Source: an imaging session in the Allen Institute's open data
# While a grating stands still, most inhibitory cells in a running mouse's visual cortex grow more active

A picture that stops changing might be expected to fade from visual cortex. Among most inhibitory neurons of this mouse, the opposite happened. Each new grating drew a burst lasting under a second, and then activity dropped. With nothing changing on the screen, two thirds of the cells then climbed back over about ten seconds, and many roughly doubled their activity from the trough. Only one cell in nine faded.

The climbing activity was also specific. Four cells in five distinguished gratings of the same orientation that, as far as can be told, differed only in where the stripes lay. Nearly a third still carried a mark of the previous grating five seconds after it had gone. Little of this depended on whether the mouse was doing its task, but the climb disappeared when it stood still. All measurements come from one hour in one animal.

## The circuit and the experiment

Other work divides the inhibitory cells of upper cortex into a few families. Parvalbumin (PV) cells inhibit excitatory neurons near the cell body, and somatostatin (SST) cells inhibit their dendrites. Vasoactive intestinal peptide (VIP) cells and SST cells inhibit each other. Layer 1 holds further types, including neurogliaform cells. In this four-month-old male, inhibitory cells of all families were targeted with the calcium indicator jGCaMP8s, so they could be watched together but not told apart.

A two-photon microscope sampled eight planes of primary visual cortex about 11 times a second. The planes were 400 µm wide and lay 36 to 284 µm deep, spanning roughly layers 1 to 3. They held 487 cell bodies after 44 probable duplicates were removed. Activity is given as fluorescence relative to baseline (ΔF/F), and a "point" is one percentage point of it.

The mouse was in the first stage of learning to lick for water when a picture changes. At this stage a static, full-screen grating stays on with no blank intervals (Garrett et al., 2020, eLife). The grating turned by a right angle 327 times, after a median of 8.9 s (range 6.8 to 41 s). Early licks postponed a change, and 18 changes came with free water. The grating took four angles: 0°, 90°, 180° and 270°. A half turn leaves a static grating's orientation unchanged, so I take 0° and 180° to differ in stripe position, or phase, and likewise 90° and 270°. The mouse ran on a disc for 84% of the session.

## Most cells dip after a change and then climb

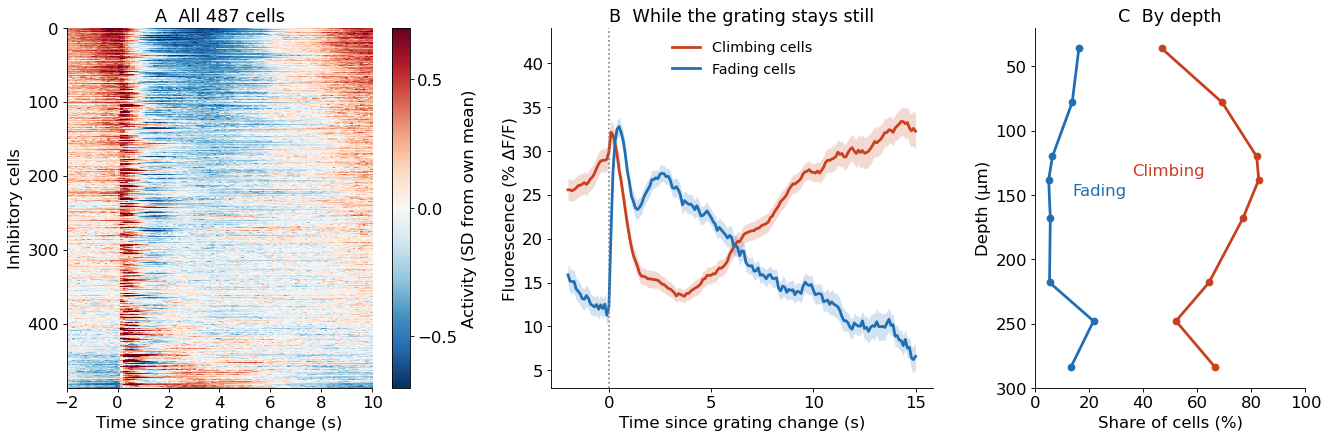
*Cells in A and B were sorted on half of the long presentations and are shown on the other half. Shading in all figures is the standard error across trials.*

**A change triggers a burst, a trough and a long rise.** Fluorescence began to rise within 0.1 s of a change at every depth and peaked at 0.2 s. This burst averaged 5.6 points and was reliable in 74% of cells. The surrounding mesh of inhibitory processes, the neuropil, burst too, and subtracting its signal in full left 53%. Sham changes, when the grating stayed put, produced no burst. By 0.9 s the population had fallen below its earlier level, and it reached bottom at 3.7 s.

The cells then parted ways. On the 120 presentations lasting over ten seconds, 329 cells (68%) rose between the trough at 2–4 s and a later window at 8–10 s. These "climbers" gained 11.6 points on average. Another 54 cells (11%), the "faders", lost 11.5 points. At least 97% of cells classed on half the trials moved the same way on the other half. On the 56 longest presentations, climbers went from 14% ΔF/F at 3 s to 31% at 14 s, passing halfway at about 7 s.

Their estimated rate of calcium events doubled before levelling off at about 9 s, which argues against a mere pile-up of indicator signal. The neuropil also brightened, but by half as much as the climbers, and 87% of them still climbed with it fully subtracted. It brightened around the faders too, so it cannot have produced their decline.

Faders behaved like conventional sensory neurons. Their burst was 13 points, against under 4 in climbers, and they stayed raised for seconds while slowly declining. Climbers made up 81% of cells at 120–168 µm, where faders were only 6%. In the shallowest plane climbers were 47%, and faders were most common at 248 µm (22%). The two names mark the ends of a continuum, with no gap between them.

**The climb goes with running but needs no pursuit of reward.** It did not come from speeding up. Climbers gained 13.0 points on the 15 long presentations with unbroken running and no licks, and 12.6 points on the 55 during which the mouse slowed. At rest, however, it was missing. While the mouse ran, climbers averaged 15% ΔF/F at 2–4 s and 30% beyond 8 s. In 38 pauses, totalling only two and a half minutes, the same windows gave 3% and 4%. Faders still faded at rest, from 10% to zero.

A rise before a rewarded event invites the reading that the cells anticipate it. The session argues against this. The climb was 12.9 points in the first twelve minutes, when the mouse hardly answered, and 13.7 points in the last half hour, after it had largely quit. While the mouse worked for water it was 8.5 points, mainly because the trough was shallower on these trials, with their licking and braking.

Other work offers a simpler mechanism. Under a sustained high-contrast drifting grating, VIP and PV cells grow more active while most SST cells decline (Heintz et al., 2022, Nature Communications). VIP cells are suppressed by most high-contrast gratings, and SST cells have the complementary preference (Millman et al., 2020, eLife). Ramps between brief stimuli also occur in naive mice, where they look like recovery from the last stimulus (Huang et al., 2026, Science Advances).

My guess is that a fresh grating drives the faders, many of them SST cells, which hold down the climbers, many of them VIP and PV cells. As the drive adapts, the climbers are released, and rise if running gives them excitation. The 20 s of presumably grey screen at either end of the session give partial support. Faders were 17 to 18 points lower on grey than under a fresh grating, both times. Climbers were 12 points higher on the closing grey screen, but no higher on the opening one.

## Climbers and faders fluctuate apart

**The same division shapes activity that the stimulus does not explain.** After the effects of gratings, running, licking and slow drift were removed, pairs of cells still fluctuated together, with a mean correlation of 0.10. Distance mattered little. The figure was 0.12 for cells lying 20–50 µm apart across the cortex and 0.09 beyond 300 µm.

A cell's time course mattered more. On trials not used to define the groups, climbers correlated with other climbers at 0.15, and faders with faders at 0.10. Across the groups the correlation was 0.02, where shuffled group labels gave 0.10. The steepest-climbing quarter of all cells formed the tightest set, at 0.27. These pairs came from planes scanned separately, which makes leakage of light an unlikely cause.

Over the whole session the groups were thus close to independent. During steady running they were moderately opposed. Single climbers and faders then correlated at only −0.03, but the two groups' average signals did so at −0.29. A common input that lifts both groups, partly cancelled by inhibition between them, would fit. So would a wavering visual drive that pushes them in opposite directions without any direct interaction. Finer groupings of cells reproduced poorly between the two halves of the session.

## The cells tell apart gratings of the same orientation

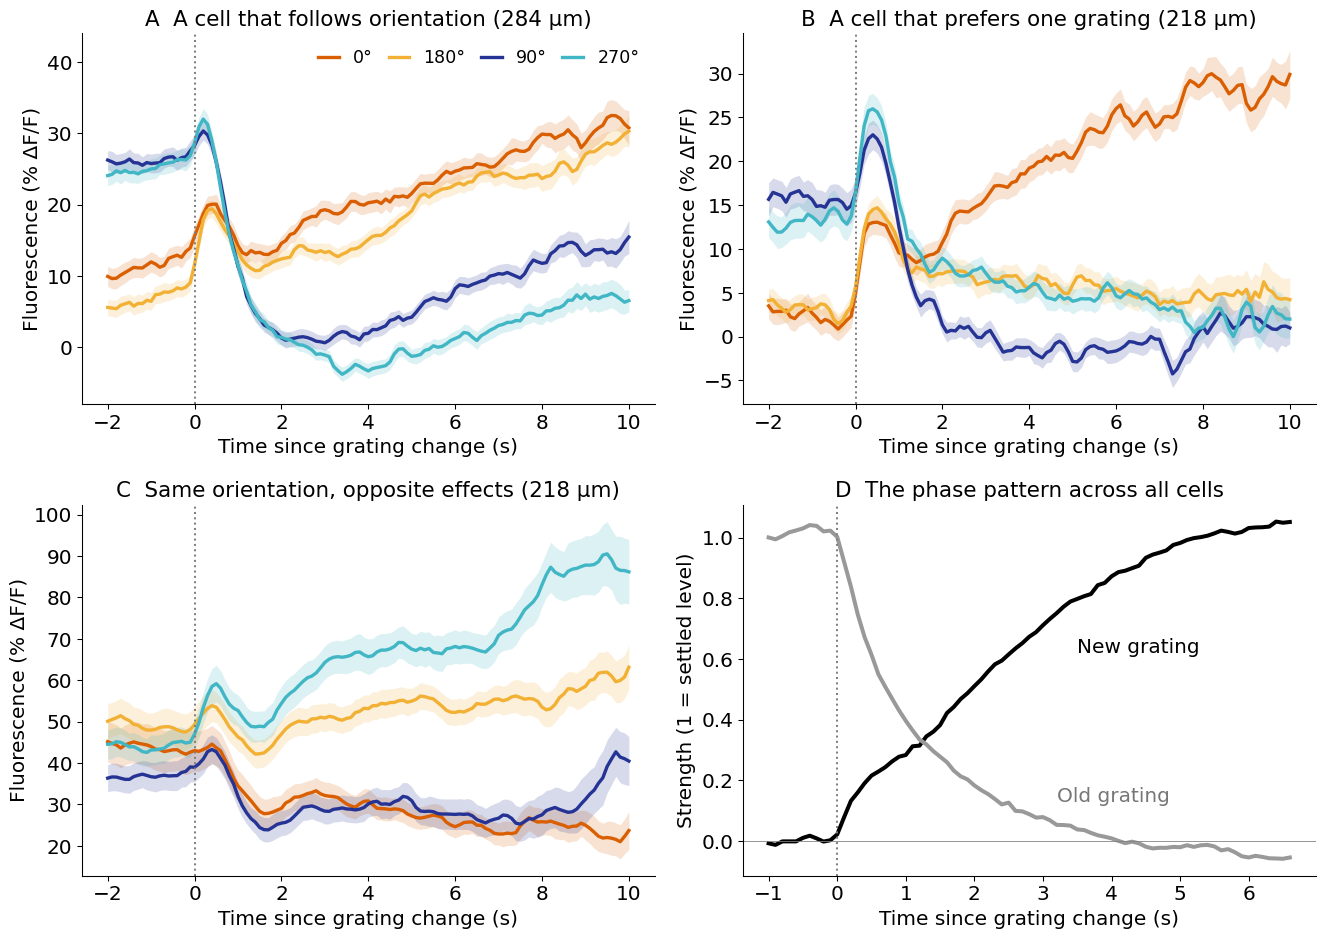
*A–C show three clearly selective cells. Warm colours share one orientation and cool colours the other. D follows the pattern of fluorescence across cells that separates two phases.*

**Phase shapes sustained activity as much as orientation does.** Inhibitory cells are often described as broadly tuned, as has been reported for VIP and PV cells (Mesik et al., 2015, Frontiers in Neural Circuits). A cell that pooled many neighbours with different receptive fields should care little where the stripes fall.

Yet 4.5–6.5 s after a change, 395 cells (81%) distinguished the two phases of at least one orientation, while 352 (72%) distinguished the orientations. With the grating sequence shifted in time, at most one cell passed the phase test. Among selective cells, the median difference between phases was 9 to 10 points, against 8 between orientations. Phase accounted for 54% of the variation among the four gratings. It mattered to climbers (78%) and faders (89%) alike.

The population identified which of the four gratings was on the screen in 98% of held-out trials. Shifted sequences gave 41%, a baseline raised by the strict alternation of orientations. Twenty randomly chosen cells were enough for 85%. The mouse did run faster in front of one orientation, 42 against 33 cm/s, but speed alone identified only 32% of gratings, and the cell counts above allow for it. The neuropil also carried grating identity, with differences four to six times smaller than those in cell bodies.

In fluorescence, the phase pattern built slowly and collapsed quickly. It took about 2 s to reach half strength, levelled off at 5–6 s and was still near full strength at 10 s. When the grating left, it halved in under 0.8 s. Phase was nonetheless signalled from the start, since the first half second identified the grating in 86% of trials. Estimated calcium events showed the pattern near full strength during the opening burst, so some of the slow growth probably belongs to calcium.

Neighbouring cells did not share a phase preference. A cell's preference correlated with that of cells within 60 µm at −0.01 for one orientation and 0.05 for the other, both within chance. Orientation preference clustered only faintly (0.12). The stripes therefore left no detectable map across the cell bodies. The probable explanation is that each cell draws on its own uneven sample of light-preferring and dark-preferring inputs, and that a grating held for seconds lets a small imbalance show.

## The old grating lingers, and preferences drift

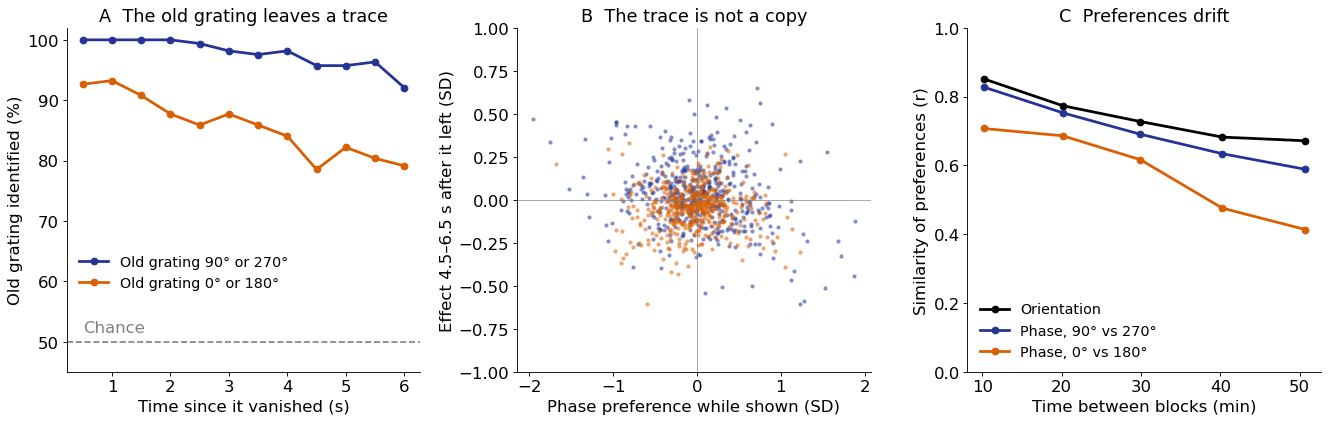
*In A, the read-out chooses between the two phases the old grating could have had. In B, each dot is one cell for one orientation, coloured as in A. C compares six successive blocks of trials.*

**The previous grating alters the response to the present one.** Each grating could follow either phase of the other orientation. At 4.5–6.5 s after the change, 153 cells (31%) still depended on which it had been. The effect was about a third the size of the effect of the visible phase. The population identified the vanished grating in 94% of held-out trials for the 90°/270° pair and 82% for the 0°/180° pair. Shifted sequences never exceeded about 60%. By 9–11 s, on about 50 trials each, accuracy had fallen to roughly 70% for the first pair and to near chance for the second.

Leftover calcium would preserve a faint copy of the old pattern, and simple fatigue would leave its negative. The trace matched neither well. Its correlation with the original pattern was −0.24 for the first pair and 0.00 for the second. In estimated calcium events it was harder to read (80% and 69%) and leaned further towards a negative (−0.33 and −0.17). The fluorescence trace remained in 119 cells after allowing for each cell's own activity just before the change. It was somewhat stronger when the old grating had been shown for longer (rank correlations of 0.26 and 0.17).

This history effect concerned which cells were active. The population's average burst did not depend on how long the previous grating had lasted, nor clearly on whether the previous change had been rewarded.

One possible source is adaptation earlier in the visual pathway. Seconds of fixed stripes should leave something like an afterimage, which would combine with the new stripes into a pattern that neither grating makes alone. This is a guess, and a mixture of slow calcium in some cells and fatigue in others could contribute. Nothing here shows that the mouse uses the trace as a memory.

**Single cells shift their preferences while the population stays readable.** Orientation preferences correlated at 0.85 between blocks ten minutes apart and 0.67 between blocks fifty minutes apart. Phase preferences fell further, from 0.83 to 0.59 for one pair and from 0.71 to 0.41 for the other. Of 324 cells selective in the first twenty minutes, 60% had the same favourite grating in the last twenty. Interleaved halves of those same trials agreed for 83%, so noise explains only part of the change.

Matching running speed raised the agreement only to 64%. A quarter of the cells brightened or dimmed by more than 20% over the hour, so the focal plane may have slipped, but the steadiest cells changed preference as often as the rest. Even so, a read-out built on the first twenty minutes identified 93% of gratings in the last twenty.

This drift need not be plasticity. A slow shift of gaze would slide the stripes across every receptive field and disturb phase more than orientation, as observed. Eye position was not available to test this.

## Running matters far more than licking

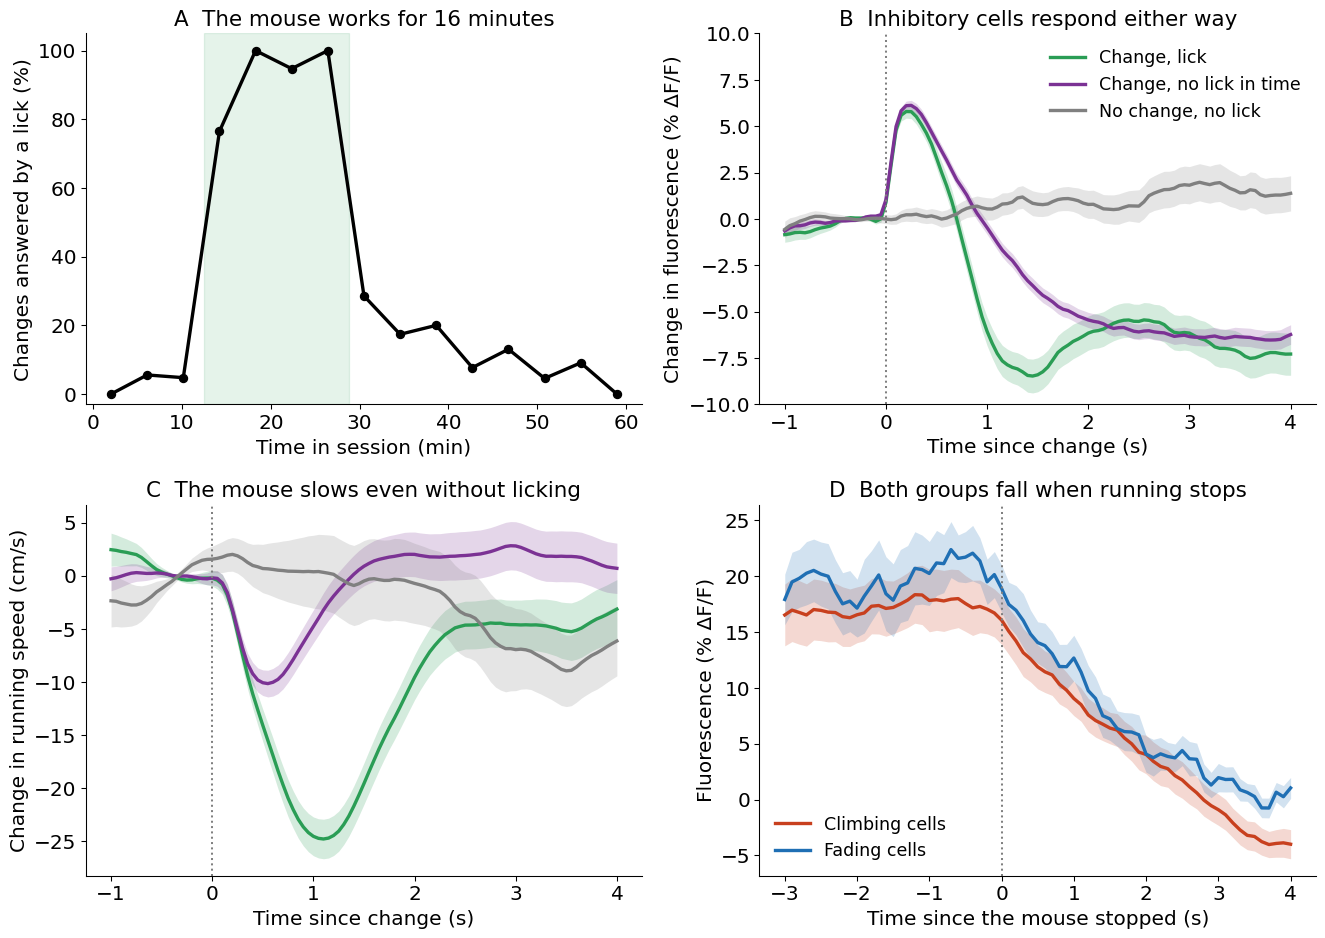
*The green band in A marks the period of steady work. B averages all cells. D averages 21 stops lasting more than four seconds.*

**The cells signal a change equally whether or not the mouse reports it.** The mouse worked in one spell, from about minute 12 to minute 29. It answered 69 of 72 changes then, with a median delay of 0.51 s, though it also licked at 7 of 15 sham changes. Outside that spell it answered 23 of 237, so answers and misses mostly come from different parts of the hour.

The inhibitory burst was 5.4 points on answered changes and 5.7 on missed ones (p = 0.44). It differed reliably in at most 2% of cells once grating, speed and time in the session were allowed for. Sustained activity identified the grating on 97% of answered and 99% of missed trials. The trough came sooner on answered trials, but the mouse also braked harder on them, and only five cells kept a difference at that time after allowing for speed.

Missed changes still reached behaviour. On 206 changes that drew no lick, the mouse slowed by 8.7 cm/s within a second, from about 42 cm/s. Sham changes caused no slowing. The long runs of misses therefore probably reflect motivation or an unsteady grasp of the rule, set somewhere beyond these cells.

**Stopping lowers nearly the whole population.** When the mouse halted for more than four seconds, 447 cells (92%) fell reliably and only two rose. The mean fall was 20 points, over three times the size of the visual burst, and it was similar in climbers and faders. The six stops with no grating change nearby gave a fall of 13 points. The decline built over seconds and was almost all in one direction, whereas a shift of focus should brighten some cells and dim others.

The effect saturated early. Mean activity was 4% ΔF/F at rest, 21% at 10–20 cm/s and no more than 23% at any higher speed. Over the whole session, the gratings uniquely explained 18% of an average cell's variance on held-out data. Running explained 9%, and licks and rewards together 0.4%.

Other work shows that locomotion raises VIP, SST and PV activity together during visual stimulation (Pakan et al., 2016, eLife), and this session agrees. The early saturation suggests a change of brain state, perhaps through neuromodulators, more than a measure of speed. Without pupil measurements, running and arousal cannot be separated.

## What this adds up to

In this mouse, early in training, the inhibitory population reflected three things at once. Its overall level followed whether the animal was moving. While it ran, the balance between faders and climbers followed how long the picture had been there. The detailed pattern across cells followed which picture it was and, more weakly, which had come before.

Rising activity in inhibitory cells need not mean rising inhibition of excitatory cells, which were not recorded. If the climbers are mainly PV cells, they could help an unchanging scene fade from the cortical output. If they are mainly VIP cells, they could restore sensitivity as the input weakens. Learning the molecular identity of the climbers would help decide between these readings.

